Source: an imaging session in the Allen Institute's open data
# After a lick, somatostatin neurons in visual cortex answer the same picture more strongly

A mouse watches a photograph flash on and off, and licks for water when a different photograph takes its place. The obvious moment for its visual cortex to respond most is the change. The somatostatin (Sst) inhibitory neurons recorded here responded most one flash later, when the decision had been made and the mouse was drinking. That flash evoked 2.4 times the usual response. After a mistaken lick, with no change and no water, the next response grew by half. A widening pupil without a lick had no such effect.

The same cells held other surprises. About half shifted their preferences among the photographs within the first hour of seeing them. A short film drove them several times harder than the task did. And one cell did nearly everything in reverse, falling silent whenever a picture appeared.

## The cells and the experiment

Other work has established the outline of this circuit. Sst cells pool excitation from many nearby pyramidal neurons and return inhibition, mostly to dendrites. Their excitatory synapses strengthen during repeated firing, so they are recruited late and by sustained activity. They inhibit, and are inhibited by, a second class of interneuron, the VIP cells. Experience shifts this balance. Novel images drive VIP cells in the task used here (Garrett et al., 2020, eLife), whereas Sst cells in layer 4 respond more to familiar gratings than to novel ones (Hayden et al., 2021, Journal of Neuroscience).

This Allen Institute session followed 14 labelled cells for 75 minutes in the primary visual cortex of one five-month-old male mouse. They lay 275 µm deep, probably in lower layer 2/3. Activity is given as ΔF/F, the percentage rise in the fluorescence of a calcium indicator, which is an indirect measure of firing.

The mouse had learned the task with other pictures and was seeing these eight for the first time. Each flash lasted 250 ms and was followed by 500 ms of grey, and occasionally a flash was omitted. Five minutes of grey screen preceded and followed the hour-long task. Ten repeats of a 30-second film ended the session.

The mouse caught 144 of 167 changes (86%), typically licking after 0.43 s. It was also impatient, licking at about 18% of the later repeats of an unchanged picture. It ran for only 3% of the task and began running in earnest about a minute after the task ended.

Thirteen cells were excited by the pictures. Their mean signal began to rise about 100 ms after flash onset and peaked near 300 ms. None responded to the 173 omitted flashes. Averages below refer to these 13, and the fourteenth cell has its own section.

## Sst gain rises after the mouse acts

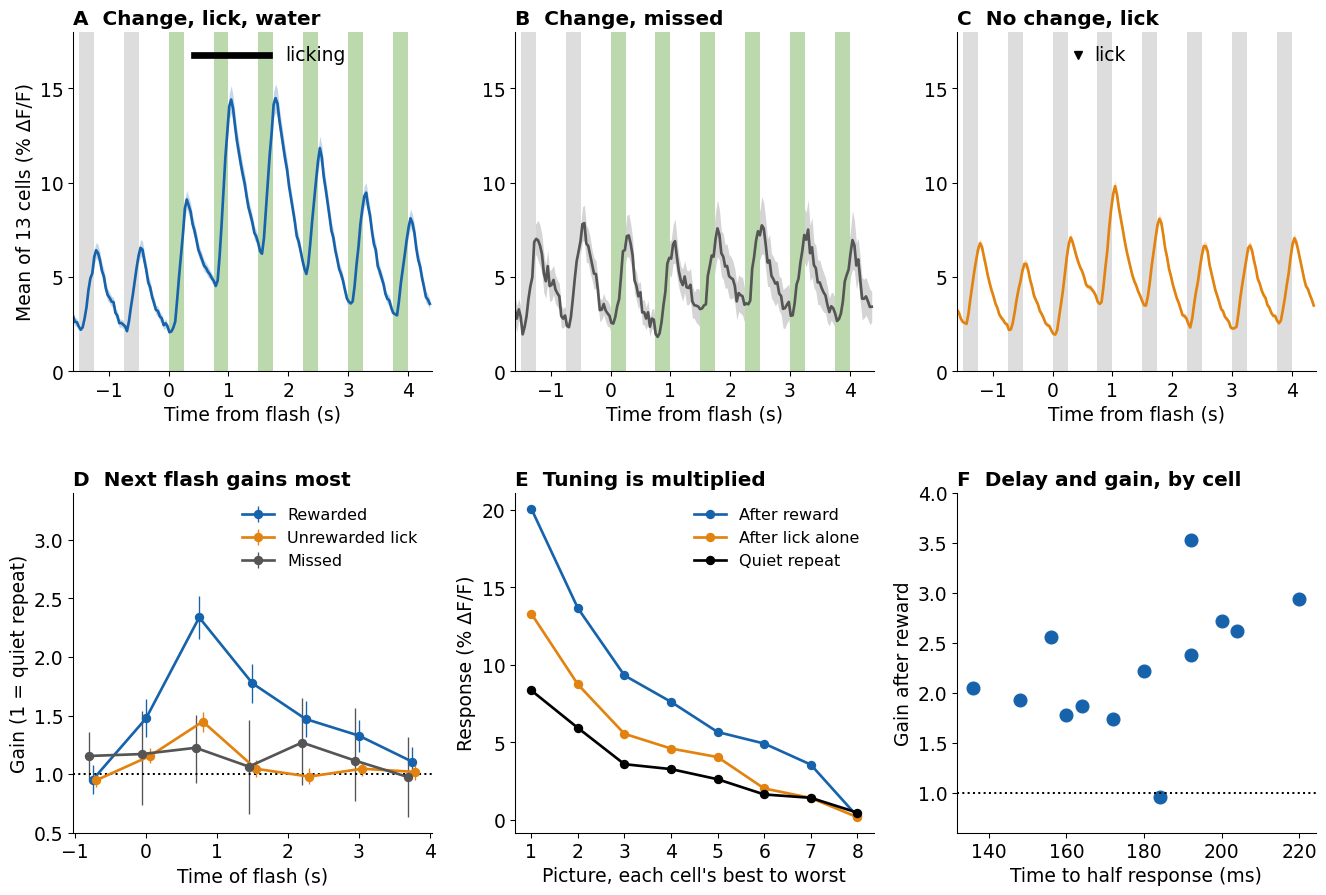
**1. The strongest response comes one flash after the change.** Panels A to C show the mean activity around three kinds of event; bars mark flashes, green once the picture has changed. Gain here means the rise evoked by a flash, divided by the rise the same picture evoked on quiet repeats at a similar time in the session. A quiet repeat is one late in a series, with no lick in the preceding two seconds.

When the mouse caught a change, the changed picture had a gain of 1.5. The next flash had a gain of 2.4 (95% interval 2.2 to 2.6), followed by 1.8, 1.4 and 1.3. The effect had largely gone within four seconds (panel D). Twelve of the 13 cells took part, with gains from 1.7 to about 3.5. The change itself counted for less than these figures suggest. In the first 200 ms, before the mouse moved, its gain was only about 1.1, and brain movement may inflate the rest.

The boost followed what the mouse did. After the 23 missed changes, the next flash had a gain of 1.3 (1.0 to 1.6). Three pictures accounted for most misses, and for those pictures the gain was 2.0 after a catch and 1.1 after a miss. Catches and misses did not differ detectably on the changed flash itself once the pictures were matched.

About 400 unrewarded bouts of licking at an unchanged picture raised the next response 1.5-fold, for one flash only. Randomly shifted lick times gave about 1.1. Neither water nor a new picture is therefore necessary. The gain was 1.35 after a single lick and 1.65 after two or three. Yet a caught change with only two or three licks so far gave 2.5, so the water or the new picture probably adds something. Licking was not always enough, either: the five changes that opened the task, with water given free, brought full bouts but no boost.

Acetylcholine is a plausible cause. Cholinergic neurons of the basal forebrain become active at the start of licking, and more so for longer bouts (Robert et al., 2021, eLife). Feedback from motor areas could do the same job. The session tests neither, and the lick may only mark some accompanying event, such as a brief surge of attention.

**2. The boost multiplies each cell's existing preferences.** After a reward, the response to a cell's best picture grew from 8.7% to 20.5% ΔF/F on average. The response to its worst picture stayed near 0.4% (panel E). The cells thus said the same thing more loudly. A single flash of activity in the 14 cells identified the picture 50% of the time on quiet repeats and 74% of the time just after a reward, against a chance level of 12.5%.

This pattern argues against an artefact of the brain movement that licking causes. Licks at a grey screen shifted the mean signal by only 1.2 percentage points, and an omitted flash after a lick produced no rise. The gain remained 2.4 on trials with little sideways brain movement during the flash, and 2.5 after the glow of surrounding tissue was fully subtracted. Allowing for calcium left over from the previous flash lowered it only to 2.3.

Slower cells tended to gain more (panel F). Cells took about 135 to 220 ms to reach half their response, and this delay was loosely related to the gain after reward (rank correlation about 0.6). One slow cell gave 14% to its best picture on quiet repeats, 14% when that picture arrived as a change, and 58% on the next flash. A cell that needs sustained input to reach threshold would be both late and very sensitive to a little extra drive. That explanation is a guess, since a nonlinear calcium indicator could produce a similar relationship.

**3. A wider pupil does not bring the same gain.** The pupil widened by 6% after an unrewarded lick and by 11% after a reward, so general arousal is the natural rival explanation. Yet when the pupil dilated without a lick, by as much as it had at the flash following a mistaken lick, the gain was 0.93 (0.82 to 1.06). From the smallest to the largest quarter of pupil sizes, measured against the surrounding minutes, gain stayed between 0.95 and 1.02.

Other movements also failed to explain it. The eyes made about 90 rapid shifts during the hour, and the next flash had a gain of 1.0. Rewarded trials had the same boost whether the gaze moved more or less, and nearly the same (2.3) when the wheel was still. The few brief runs without licking left the mean gain near 1.0. Whatever reached these cells was tied more closely to the trained action than to the arousal that the pupil reports.

## Preferences move during the first hour

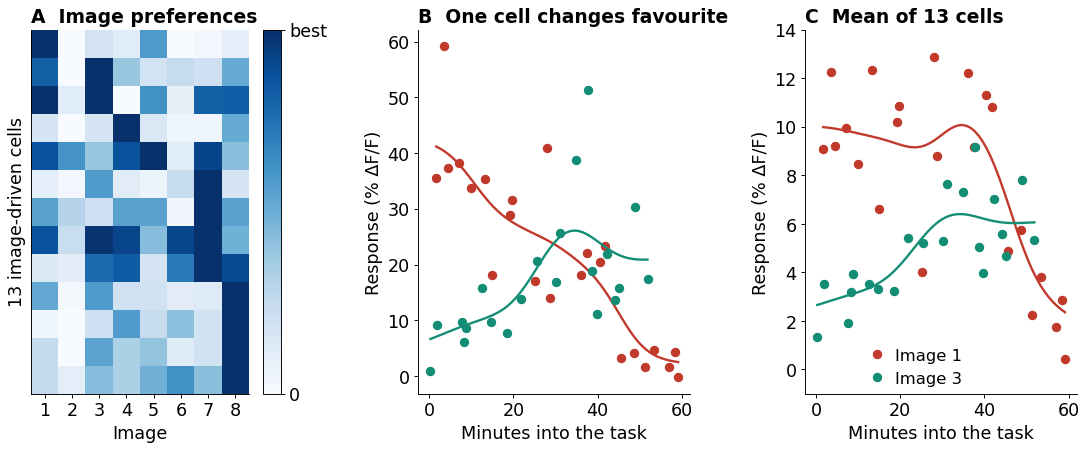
**4. The cells are selective, and what they select changes.** All 13 cells distinguished among the pictures, and six of the eight pictures were the favourite of at least one cell (panel A). Eight cells gave more than half their best response to only two or three pictures; the other five did so for five pictures. The six favourites drove the group about equally. The other two, though matched in brightness, evoked only a fifth and a third of the group's best response. Sst activity in this patch of cortex therefore depended on the scene, probably because each cell samples a somewhat different set of pyramidal neurons.

If familiarity simply recruited Sst cells, all responses should have grown through the hour. The overall mean instead went from 4.1% to 5.4% to 4.6% across the three thirds of the task, while individual pictures moved in opposite directions. Between the first and last 20 minutes, the response to picture 3 doubled, from 3.0% to 6.1%, and rose in 11 of 13 cells. The response to picture 1 halved, from 9.9% to 4.9%, and fell in 11 of 13 (panel C, where each dot is one series of repeats). Most of that fall came in the last ten minutes, when several other pictures also weakened and picture 3 was hardly shown. The most striking cell swapped favourites well before then, and over the hour fell from 35% to 7% for picture 1 while rising from 8.5% to 20% for picture 3 (panel B). The mouse caught 82% of changes in both the first and last thirds.

These are the clearest examples. Seven of the 13 cells showed picture-specific trends beyond any common rise or fall in their responses (each p < 0.01), and six still did without the last ten minutes. The focus did drift, changing the resting brightness of cells by between −18% and +52%. However, a cell drifting out of focus should lose all its responses together. Both trends persisted on quiet repeats, and measured gaze did not account for the swap. An apparent rise for picture 4 was less convincing, since it almost vanished on quiet repeats.

Because most cells moved in the same direction, the change probably arose in input they share. Early learning about the new pictures is one possibility. Another is a slow change in state or in the optics of the eye, since the pupil widened by 18% over the hour. Without familiar pictures for comparison, the session cannot decide between them.

## The film reveals how much the cells can do

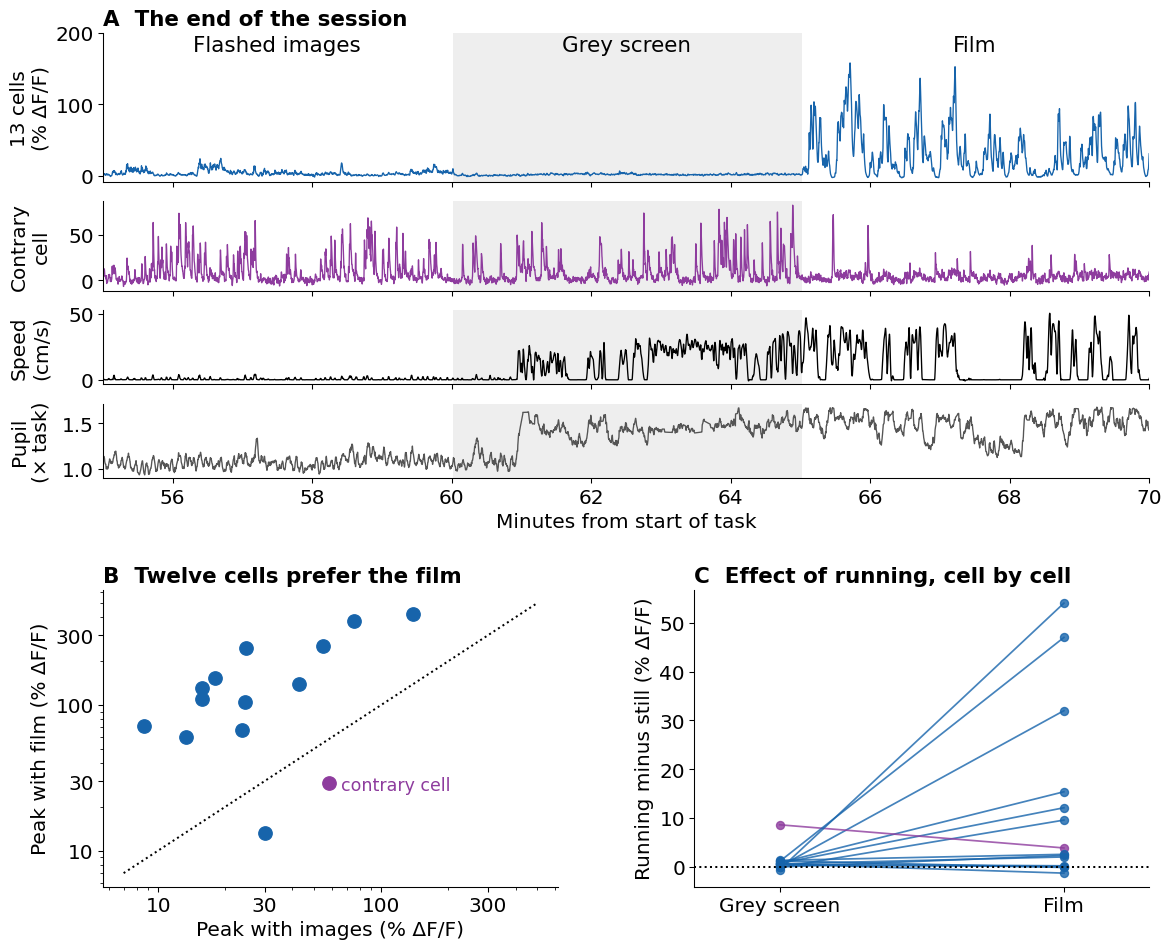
**5. The task uses a small part of these cells' range.** Mean activity was about 2 to 3% on the grey screen, which is close to the floor of this measure. It was 4.9% during the task and 32% during the film (panel A). In 12 cells, peak activity, meaning the level exceeded 1% of the time, was 2.8 to 9.8 times higher during the film (panel B). The strongest reached 420%. These responses followed the film's content, with correlations of 0.44 to 0.82 between repeats.

The mouse was more aroused by then, but arousal alone is unlikely to explain the difference. Through one whole repeat it stood still, and the cells averaged 23%. At moments in the task when the pupil was nearly as wide as in that repeat, they averaged 4.3%. The jump also came within seconds of the film's start, too abruptly for focus drift.

The pictures alone would have suggested that two cells were nearly unresponsive. Their best flash responses were only 2.5%, yet they peaked at 72% and 130% during the film. One picture-driven cell went the other way, peaking at 30% in the task and 13% in the film, though its signal had been fading. Completely silent cells might not have been detected at all.

Continuous motion probably suits synapses that strengthen with sustained input, whereas a 250 ms flash ends while the response is still building. The film was also probably familiar from earlier sessions, while the novel pictures may have held Sst cells down by driving VIP cells. Calcium accumulation during a continuous stimulus will exaggerate the contrast, so the ratios should not be read as ratios of firing rate.

**6. Running matters for some cells, and only with something to see.** On the final grey screen the mouse ran at about 20 cm/s, with a pupil 46% wider than during the task. The 13 cells barely changed, rising by less than one percentage point on average (panel C).

During the film, comparing the same scenes with and without running, four cells were 1.7 to 3.3 times as active when the mouse ran. Four others barely changed, and the remaining five showed uncertain increases. The evidence is modest. The group's rise from 24% to 38% was of borderline significance, and it shrank to 30% without the single strongest repeat, although three of the four cells kept their effect.

Other studies find that running enhances Sst activity during visual stimulation but has little effect, or the opposite one, in darkness (Pakan et al., 2016, eLife; Dipoppa et al., 2018, Neuron). Dipoppa and colleagues, however, found that a grey screen was enough for running to excite most Sst cells. Here it was not, although small changes in firing could have escaped detection. Running may scale the visual excitation that these cells receive, leaving little to scale on a blank screen.

## One cell works in the gaps

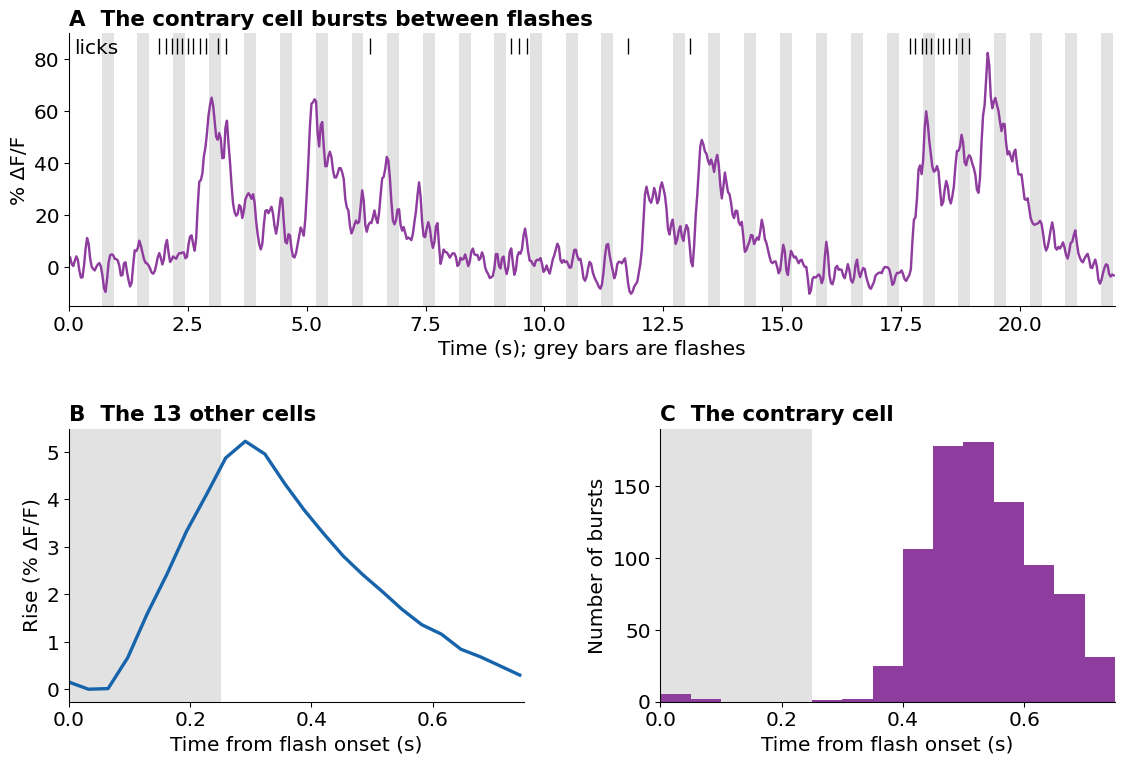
**7. A contrary cell is excited around actions and silenced by pictures.** The fourteenth cell produced large bursts, seen as abrupt calcium rises of at least 20 percentage points (panel A). They came 10 to 13 times a minute on the grey screen and 14 times a minute during the task. The flashes hardly altered their number but strictly controlled their timing. Of 840 bursts, only 3 fell between 100 and 350 ms after flash onset, where even spacing would have put 280. That is the interval in which the other cells' signals rise (panels B and C).

When a flash was omitted, the silence disappeared too: 7 of 22 bursts fell in the same interval, the expected third. The picture itself, then, imposed the pause. The timing of licks did not create it, because it held for bursts far from any lick. The film cut bursting to about two a minute, and 9 of those 11 bursts came when the other cells were in the lowest quarter of their activity.

Bursts tracked behaviour. One came within 1.5 s of 60% of the flashes that drew a mistaken lick and 56% of caught changes, but only 9% of missed changes and 11% of flashes with no licking. Bursts accompanied licks on the grey screen as well. The cell followed pupil size during the task (correlation 0.45), and it alone rose substantially with running on the grey screen, by 8.6 points. It does not seem to cause the boost in its neighbours, whose gain was 0.84 after its bursts when there was no lick.

The simplest account is that this cell receives excitation related to action and arousal, together with strong visually driven inhibition. The recorded Sst cells are unlikely to supply all that inhibition, since the picture that barely drove most of them still imposed the pause (2 of 149 bursts fell within it). The cell resembles VIP cells, many of which are suppressed by high-contrast stimuli and are active during running (Millman et al., 2020, eLife). Its identity is uncertain. It was dim and may have lain partly outside the focal plane, and this mouse line is known to label a small share of other interneurons, notably fast-spiking ones (Hu et al., 2013, Frontiers in Neural Circuits).

## What this suggests about the circuit

In this mouse, the scene determined which Sst cells responded, and their strength varied with behaviour. Licking and running did little to 13 of the cells without a visual stimulus. In the fourteenth the arrangement was reversed: bursts accompanied behaviour, and vision determined when they could occur.

If the calcium signals reflect inhibition delivered to pyramidal dendrites, that inhibition is modest while the mouse waits for a change and grows in the second or two after it responds. It might damp a picture that has already been acted on, or limit which synapses change when the reward arrives. It might also simply keep pace with a boost in the pyramidal cells, which were not recorded. These remain guesses drawn from 14 cells in one animal. The timing does show that the largest Sst response in the task came too late to help detect the change.

